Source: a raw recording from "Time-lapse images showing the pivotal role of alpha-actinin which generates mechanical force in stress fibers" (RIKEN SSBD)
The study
The authors reduce the actin crosslinker alpha-actinin in mouse C2C12 myoblasts with an shRNA against all four isoforms (a knockdown, not a knockout) and compare them with cells expressing a non-targeting shRNA. The dataset holds confocal movies of stress fibers, FRAP of GFP-actin, and phase-contrast migration movies on glass or soft gel.

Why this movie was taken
It is one of several recordings for a single-cell migration assay, collected to compare knockdown and control cells on stiff and soft surfaces. Here, live knockdown cells were seeded sparsely on a fibronectin-coated 2.3 kPa polyacrylamide gel and grown overnight. Grey is phase contrast (37 C, 5% CO2); there is no fluorescence. Single panel, 25 frames, 10 min apart, 0 to 240 min; 0.441 µm per pixel, field 353 x 265 µm. No stimulus or drug is recorded. One of 7 focal planes (2 µm apart), the sharpest overall, is shown throughout. Contrast is fixed, so bright halos may clip; drift and background are uncorrected. Stationary blurred rings or shading are probably out-of-focus material or optics, and whole-field brightness changes are probably instrumental (both inferred).

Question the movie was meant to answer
How, if at all, do alpha-actinin knockdown cells move and change shape on a soft gel over 4 hours?

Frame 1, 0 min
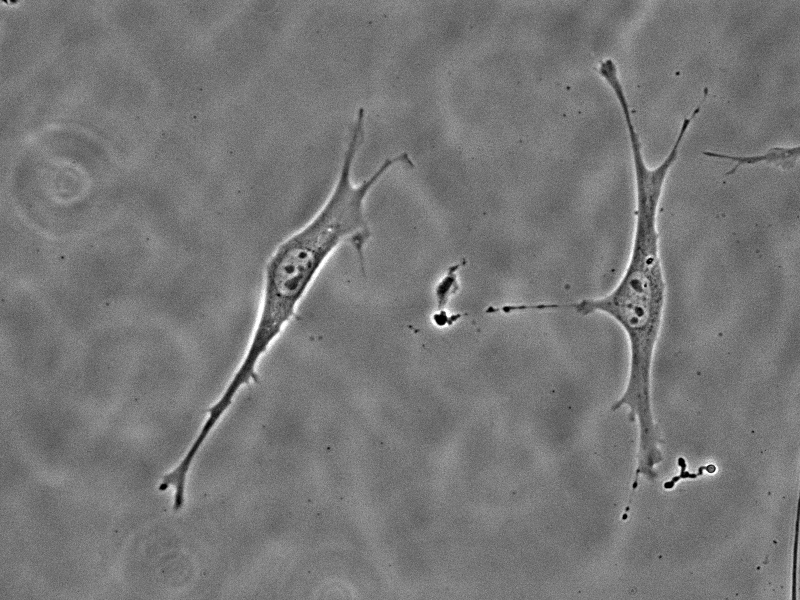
These are two C2C12 myoblasts pulling on a soft, fibronectin-coated gel with a weakened actin crosslinking system. A myoblast normally crawls by polymerizing actin at its front, gripping fibronectin through integrin adhesions, and using myosin II to pull the body forward and detach the rear. Alpha-actinin crosslinks actin filaments in stress fibers and helps link them to adhesions. The knockdown therefore probes whether, with less of it, a cell can still balance protrusion, grip and contraction on a 2.3 kPa surface that yields under load.

Both cells are attached and strongly polarized in shape, each stretched to about 200 µm tip to tip around a swollen nuclear region with dark nucleoli. The left cell is a spindle, with a broader end split into narrow arms and a long tail ending in a small fork. The right cell extends several arms, including a side process drawn out into a thin, beaded strand. Such strands are probably retraction fibers or poorly supported extensions, which one frame cannot separate. Neither cell shows a broad, fan-like lamellipodium. Slender shapes are also common in unmodified myoblasts on soft gels, so the knockdown cannot be credited without controls. Phase contrast shows neither stress fibers nor adhesions, and travel direction is still unknown.

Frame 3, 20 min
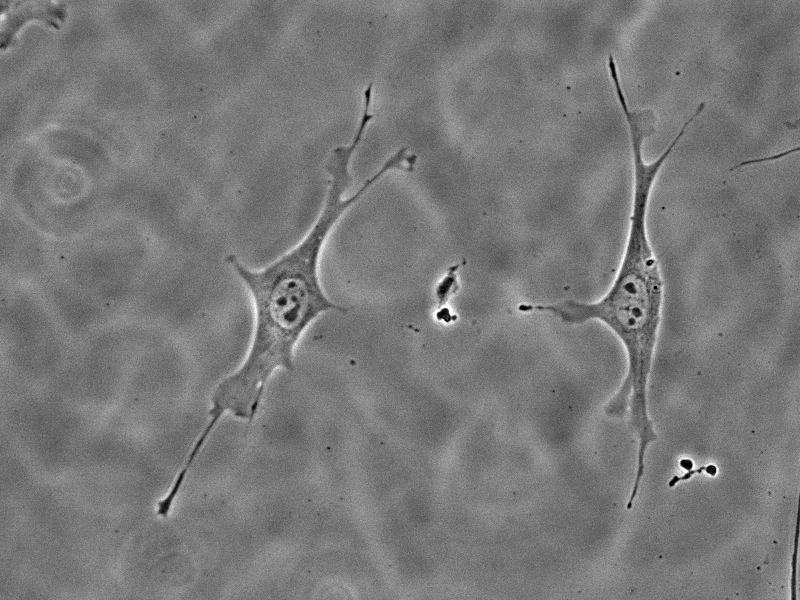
The two myoblasts are remodelling fast but doing so locally, making small protrusions at many sites instead of committing to one front. In the left cell, new processes sprout from both flanks of the nuclear region by 10 min, and a ruffled one beside the long lower process gives way by 20 min to a broad, thin sheet. Actin polymerization probably drives these sheets. The nucleus shifts about 14 µm toward that lower end, mostly in the first 10 min, while the far tip stays anchored and the process thins to a strand. Calling it a "tail" was therefore premature, because it may now be the leading side.

The right cell's nucleus hardly moves. Its side strand shortens by about 16 µm, supporting retraction, yet its base widens again by 20 min; a lower side process extends and then partly withdraws. Competing contraction and adhesion probably keep this cell in place. Without controls, none of this can be assigned to the knockdown.

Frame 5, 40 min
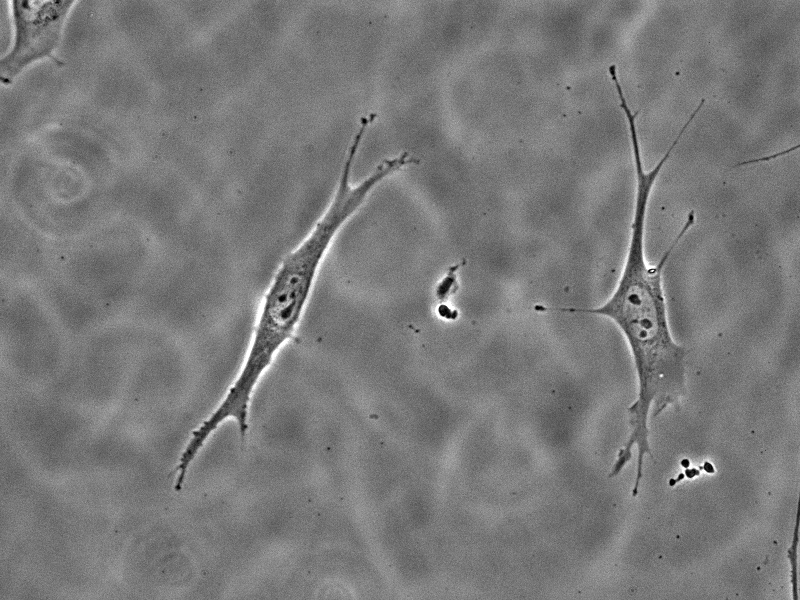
The left myoblast has pulled in its side protrusions and slimmed into a spindle without travelling. Both flank processes are gone by 30 min, while its lower end splits into two fan-like sheets and one upper arm flares. By 40 min these have narrowed to dark, knobbly arms, and the far upper and lower tips have each drawn in about 12 µm. Contractile tension probably outlasted weak adhesions, and the brighter phase halo suggests a thicker body. The nucleus stays put, so my suggestion that the lower end was leading is not supported.

The right cell redistributes protrusion: the widened base of its side strand collapses, while the opposite flank grows a slender process and, by 40 min, a broad, thin sheet below the nucleus. Its nucleus shifts only about 5 µm toward that end.

A third cell moves into the field, bringing its nucleus into view, so at least one cell on this gel translocates. Why the others stall remains unresolved.

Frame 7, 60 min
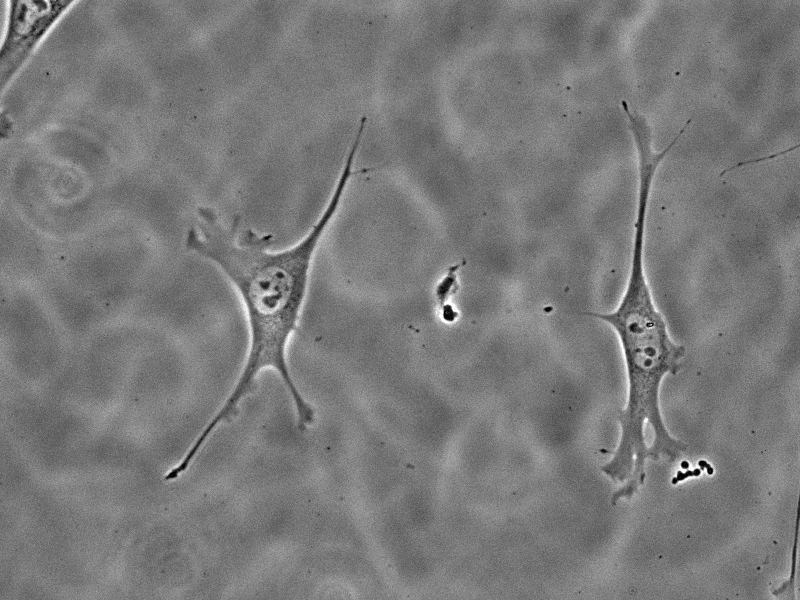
The right myoblast is starting to polarize, while the left one has re-spread into four arms and is being pulled in several directions at once. In the right cell, the nucleus moves about 12 µm toward the lower end, where thin sheets spread and leave a gap between two branches. Meanwhile the upper tip draws in about 16 µm, and one side process disappears. Protrusion in front and contraction behind probably drive this, but a new flare near the upper tip shows that protrusion there is not suppressed. Its other side strand thins until only the stretch nearest the cell is easily seen, yet the dark tip creeps about 4 µm toward the body, so a very fine thread probably still tethers it, as expected of a retraction fiber.

In the left cell, a flank process appears by 50 min and broadens into a ragged sheet, and a lower process grows out. One upper arm shrinks to a thread. The body widens and loses much of its halo, suggesting flattening, so the earlier slimming was reversible. The nucleus shifts only about 8 µm, toward the new sheet, probably because other arms still hold. It also starts to turn, by nearly 20° between 50 and 60 min, so the pulls on it are probably unbalanced.

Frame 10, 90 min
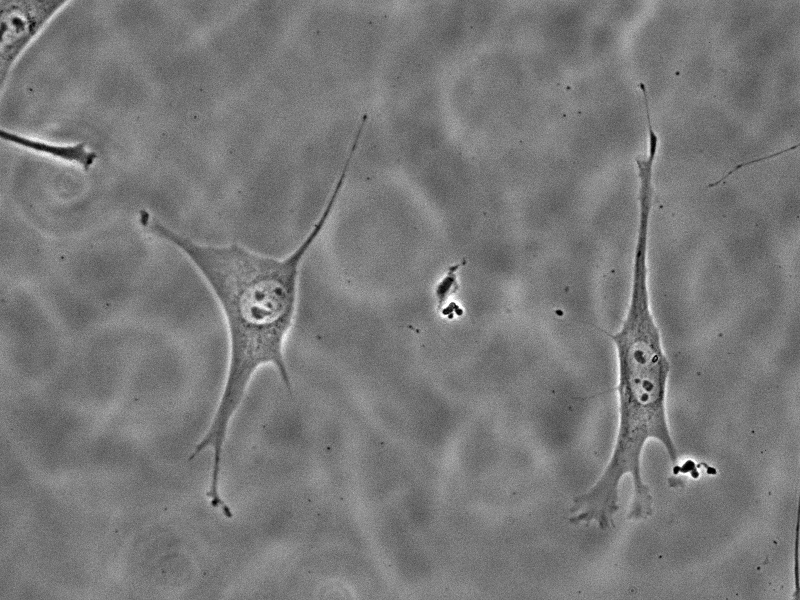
The right myoblast is now advancing persistently, while the left keeps swapping arms and gains little ground. The right cell's nucleus moves another 14 µm or so toward the branched lower end, where ruffled sheets reach about 10 µm farther, but its rear is not simply retracting. The upper flare collapses to a thread as its tip re-extends, and a thin sheet then spreads up this process between 80 and 90 min, perhaps as an outward actin-driven wave. Body movement without rear release would stretch the cell. A faint thread still joins the dark tip of its side strand, which is drawn in about 5 µm.

In the left cell, one upper arm extends about 22 µm, a second lobe grows and collapses, and the lower process re-spreads beside its old tip before narrowing. The nucleus shifts only about 6 µm, probably because several arms still resist one another, but it keeps turning in the same sense, by about 25°, its nucleoli moving as one rigid pattern. In isolated Caco-2 cells actin and myosin II drive nuclear rotation (PMC12387757); whether they do so here is not shown.

At the left edge, a thick process advances roughly 40 µm; its cell body is out of view, so this need not be translocation.

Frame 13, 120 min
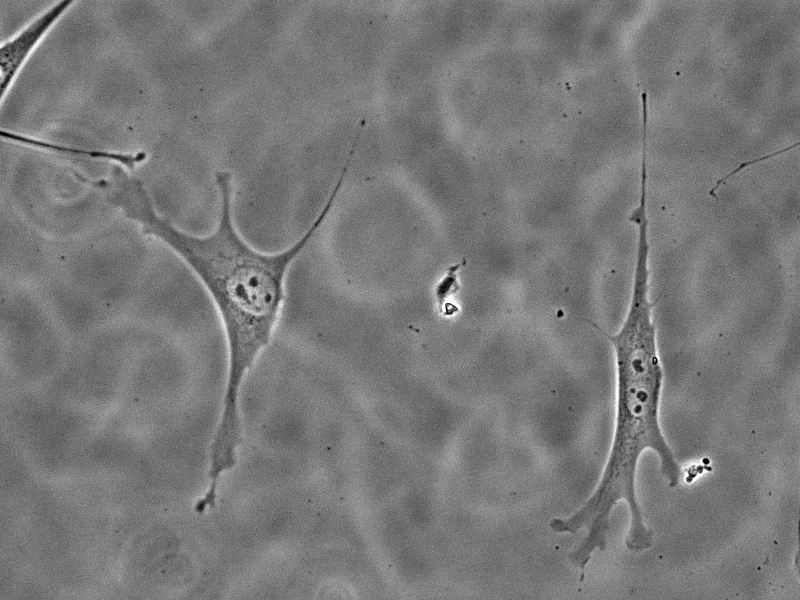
The left myoblast is beginning to favour one direction. Its upper arm nearest the neighbour's process sheds its dark tip, spreads a fan-like sheet by 110 min and reaches some 20 to 25 µm farther by 120 min, with a thin extension beyond. The nucleus follows by about 8 µm, mostly after 100 min, so protrusion came first and traction from the new sheet probably pulled the body. The nucleus also turns fastest now, by 50° or more in 30 min, so the cytoskeleton probably pulls off-centre as the cell changes axis. Another arm buds from ruffles beside the favoured one, the opposite flank process is absorbed, and the far upper arm thins without losing its tip. The lower end still re-spreads, so polarity is incomplete.

The neighbour's process advances about 20 µm until it meets or nearly meets the sheet. This image cannot show adhesion, and attraction is unproven.

The right myoblast's lower branches gain about 15 µm, but its nucleus only about 5 µm, roughly a third of its advance in the previous half hour. The sheet along its rear process collapses to a thread while the tip holds, so the rear probably still resists.

The third cell's nucleus leaves the field, confirming translocation.

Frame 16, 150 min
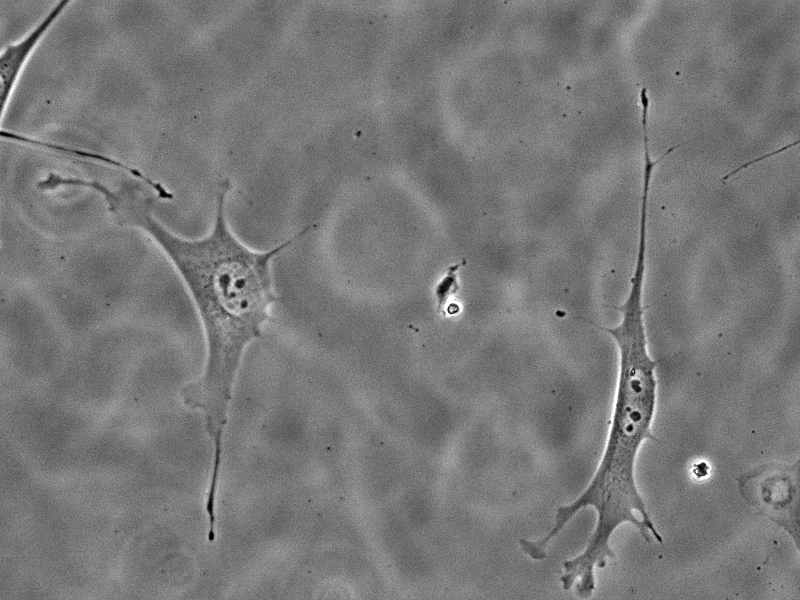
The left myoblast moves by releasing a trailing arm, while the right advances without lasting release of its rear. In the left cell, the far upper arm dwindles to a faint thread by 130 min and is a stub by 140 min, some 60 µm shorter, probably because its adhesion failed under tension. The nucleus gains another 8 µm or so toward the favoured arm, whose tip reaches about 15 µm farther, and it turns a further 35° or more. Yet a new spike regrows from the stub, the flank ruffles, and the lower process lengthens and re-spreads.

The neighbour's process advances about 20 µm alongside that arm. Neither withdraws, so contact, if made, does not stop them.

The right cell's nucleus moves steadily, about 9 µm, behind shifting lower branches. Its rear draws in by about 30 µm at 140 min, then reaches its old extent along the same line by 150 min, perhaps refilling a thread left attached.

A broad, flat cell enters from the right edge, nucleus included, so spread shapes also occur on this gel.

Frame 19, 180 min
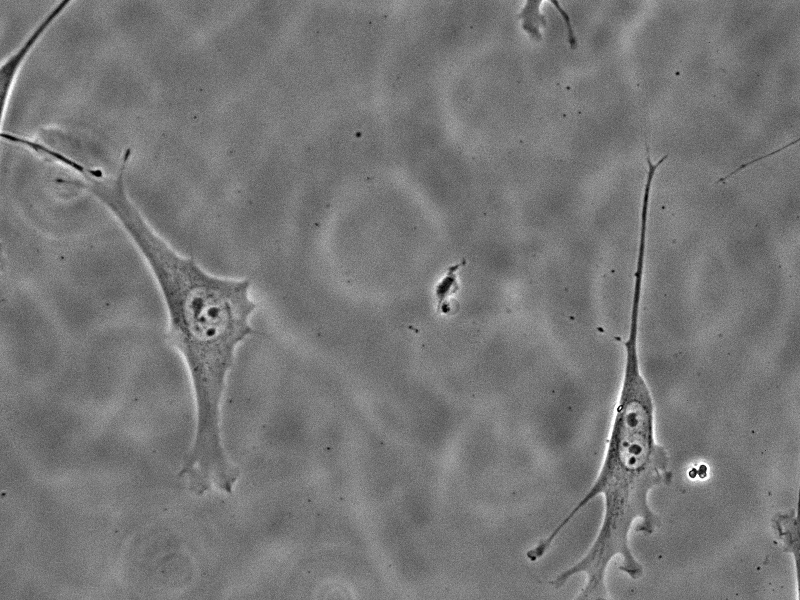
The left myoblast has switched back toward its lower end. The nucleus travels about 16 µm, first toward that end and then away from the spiky flank rather than up the favoured arm, and its turning slows to about 15°. The upper side spikes are absorbed. The lower thread draws in about 20 µm, mostly by 160 min, while thicker cytoplasm and a fan-like sheet advance along it, so the end probably remains an anchored traction site.

The neighbour's process lies across the upper arm at 160 min, then pulls back about 30 µm between 170 and 180 min while the arm's far branch thins. Contact-induced retraction is possible, but so is ordinary arm turnover. The flat cell's nucleus leaves the field by 160 min and its sheet gives way to narrow arms.

The right myoblast draws in its rear before it speeds up. The rear tip is about 30 µm shorter by 170 min while the nucleus has gained only about 5 µm; the nucleus then jumps about 10 µm in the last 10 min, its fastest step so far. Weakened rear adhesion under steady contraction probably freed the body, though one sequence cannot prove it. Its side strand breaks into beads, the outermost staying behind on the gel, and new lobes form along one flank.

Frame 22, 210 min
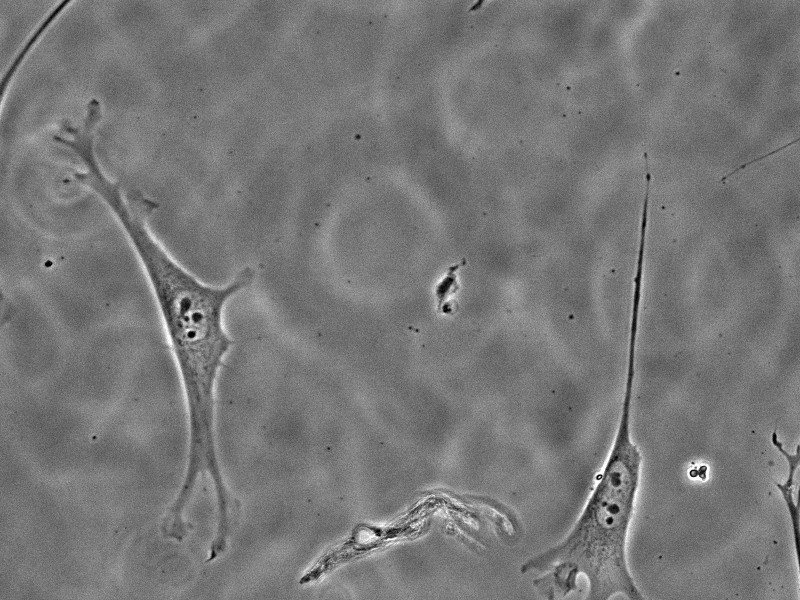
The right myoblast holds the fast pace it had reached by 180 min: its nucleus advances about 9 µm every 10 min, roughly 28 µm in all. The broad front sheet cannot have started this burst, because the slender side process shortens, widens and merges with the lower branches only from 190 min; it may help to sustain traction. Much of the front now lies outside the field, so its grip cannot be fully judged. Rear release is only partial: a beaded thread reaches back about 15 µm by 190 min and is drawn in again by 210 min, the thicker tip gains just 10 µm or so, and the process lengthens behind the body. The side strand has let go by 200 min, leaving one bead on the gel.

The left myoblast instead stretches at both ends. Its lower fan splits into two thin arms reaching about 30 µm farther, while the neighbour's process withdraws completely by 200 min and the upper arm re-spreads fingers there. Flank protrusions turn over, and the nucleus shifts only about 6 µm, probably because these pulls oppose one another.

The folded, fibrous object that appears at 210 min is probably drifting material, not a cell that crawled in.

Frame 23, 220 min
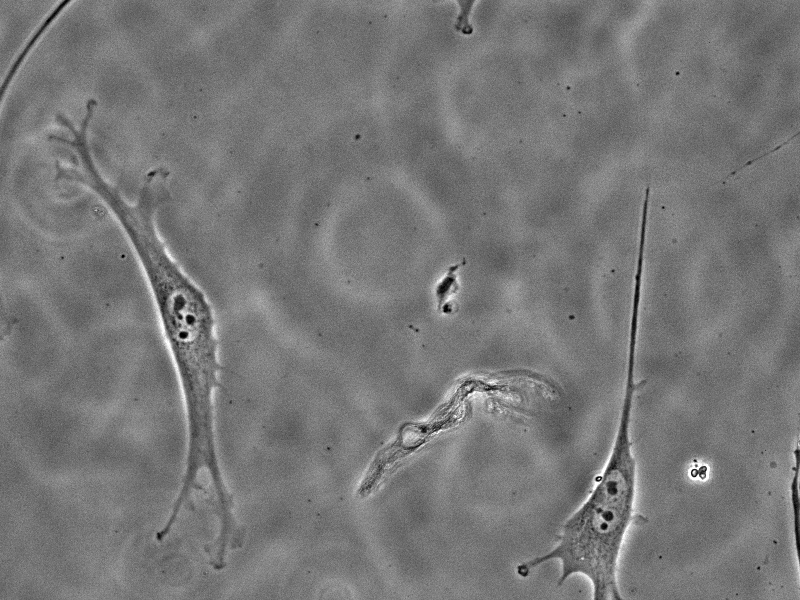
The right myoblast has slowed as the visible part of its front gives way. Its nucleus advances only about 4 µm, less than half the recent pace, while the broad lower-left sheet collapses into a dark-tipped arm and concave edges form between the remaining branches. Losing that sheet may have cost it forward traction, although ordinary pauses look the same and the other front branches run out of the field. The rear still shortens: the dark knob and fine thread at its tip are gone, leaving the tip roughly 15 µm short of the thread's old end. Small spikes appear on the flanks.

The left myoblast keeps trading arms without travelling. Its flank process beside the nucleus is absorbed while the side lobe on the upper arm extends about 14 µm, yet both lower arms hold their reach. The nucleus shifts only about 3 µm, away from the lost process, as expected if one lateral pull had been removed.

The fibrous object moves about 50 µm with its shape almost unchanged, supporting drift rather than crawling.

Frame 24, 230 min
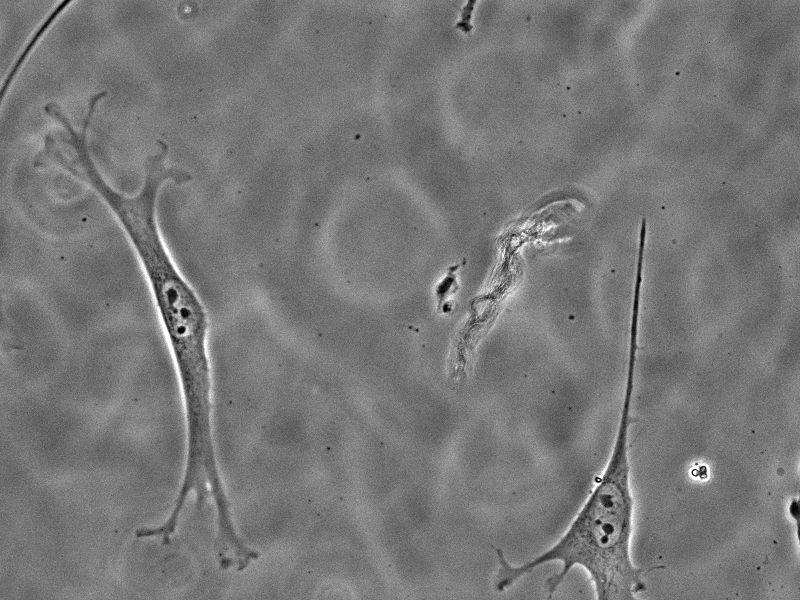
The right myoblast regains speed as its rear lets go. Its rear tip draws in about 14 µm while the nucleus advances only about 6 µm, so the trailing process shortens instead of lengthening. Contraction is probably now outpacing rear adhesion. At the front, the dark-tipped arm left by the collapsed sheet was not a dead end: it reaches about 10 µm farther and forks, a short branch grows beside it, and a new process appears on the opposite flank. The spikes along the rear process shrink, so protrusion is concentrated nearer the front.

The left myoblast again spreads at both ends. Its upper side lobe extends about 14 µm and splits, the lower arms grow sideways feet as the sheet between them recedes, and the flank spikes are absorbed. The nucleus moves only about 4 µm toward the upper arms, consistent with opposing pulls.

A thin process at the upper right disappears from view. The fibrous object shifts and rotates as one piece, again indicating drift.

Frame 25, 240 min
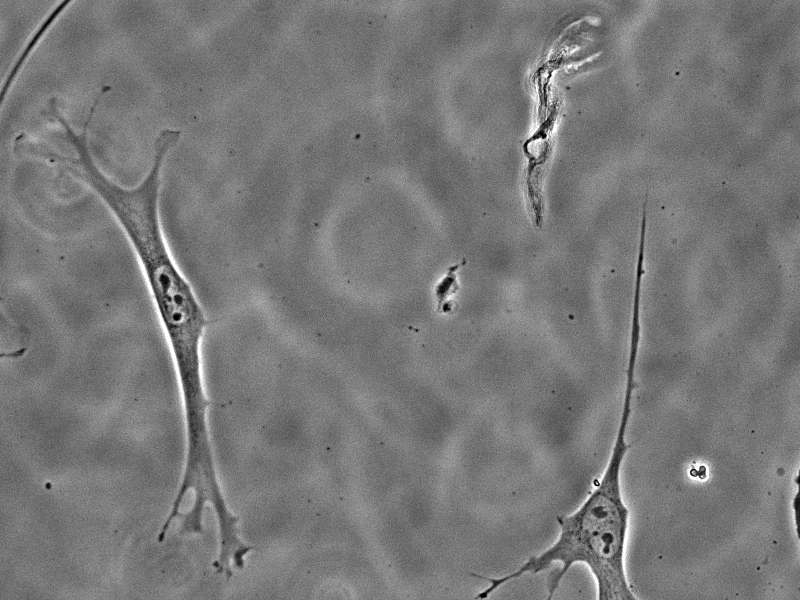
The right myoblast keeps crawling, but the release of its rear does not last. Its nucleus advances about 5 µm, while the rear tip, drawn in by 230 min, reaches back about 12 µm as a faint taper. Cytoplasm may have refilled a very fine thread left attached, but none is clear at 230 min, so regrowth is equally possible. Its front arm loses one fork and gains about 10 µm, a spike appears on that flank, and the opposite process is absorbed.

The left myoblast's nucleus moves about 6 µm toward the upper arms. There one branch sends a thin sheet about 13 µm farther and the split lobe fuses into one blunt process, while a lower foot withdraws to a dark tip. Traction may briefly favour the upper end, but a new lower lobe keeps polarity incomplete.

Over four hours, these knockdown cells could protrude, contract and translocate, but direction and rear release were unstable. That cannot be credited to alpha-actinin loss: fibroblasts with normal alpha-actinin also migrate discontinuously, with transient protrusions and abrupt tail retractions (PMC10881163).

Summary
A myoblast crawls when protrusion, adhesion and contraction favour one end and the other end lets go. In these alpha-actinin knockdown cells all three processes probably operate, but often at competing sites. Over the first hour both central cells turned over arms and sheets; the left became four-armed, while the right began moving toward its branched lower end. From 60 to 150 min the right nucleus kept advancing, more slowly after 90 min. The left cell extended an upper arm, then lost another by 140 min, and its nucleus turned in one sense by about 140° between 50 and 150 min. The right cell was fastest from 170 to 210 min, about 38 µm in 40 min. Its rear drew in before this burst; a broad front sheet formed only once the burst was under way, and the cell slowed as that sheet collapsed at 220 min. By 240 min the right nucleus had moved about 100 µm net and the left about 55 µm. The left cell's path was less consistent, switching toward its lower end by 180 min and toward its upper arms by 240 min. Phase contrast shows no actin, adhesion or force, so the mechanics are inferred.

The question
The movie answers this partly. It clearly shows that knockdown cells can move on soft gel: averaged over four hours, net nuclear speed is about 25 µm/h on the right and 14 µm/h on the left. The frames at 0, 60, 150, 210 and 240 min show this, along with repeated shape change: arms sprout, fan into sheets, narrow and are withdrawn, and rear release is incomplete. A third cell's nucleus also crosses a corner of the field between 40 and 110 min. The movie cannot say what the knockdown changed, because it has no control or stiff-surface comparison and only two well-followed cells, and parts of the right cell's front leave the field from about 170 min. In two control movies on the same gel, nuclei moved roughly 15 to 90 µm net over four hours; those cells too reversed direction or trailed long tails. The ranges overlap in this small sample.

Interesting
1. The right cell's nucleus outruns its rear, but not steadily: the nucleus-to-rear-tip distance is about 105 µm at 0 min, 130 µm at 120 min, near 100 µm at 140 min and 150 µm at 240 min. Rear adhesions may release too slowly, or contraction may be weak. The fluctuating distance is measured; the cause is not. Traction force microscopy with labelled paxillin, in knockdown, rescued and control cells, would test it.

2. Cytoplasm appears to re-enter a thin thread along the left cell's lower end (150 to 180 min). The right cell's rear also retraces its old line at 150 min, but its thread at 190 min takes a new angle and no clear thread precedes the taper at 240 min, so regrowth is as likely there. Membrane-labelled imaging every few seconds, plus laser cutting of threads, would separate these.

3. The left nucleus rotates as a rigid body by about 150° over four hours, while the right cell's nucleus ends close to its starting orientation. Shifting off-centre pulls during re-polarization could turn it; actin and myosin II drive nuclear rotation in isolated Caco-2 cells (PMC12387757). The rotation is clear, but one cell cannot give the cause. Blocking myosin II, and separately disconnecting the nucleus from the cytoskeleton, would test it.

4. A neighbour's process lies across the left cell's upper arm at 160 min, pulls back by 180 min and is gone by 200 min. This could be contact-induced retraction, but one event makes it a weak case. Compare retraction rates after many contacts with those of untouched arms.

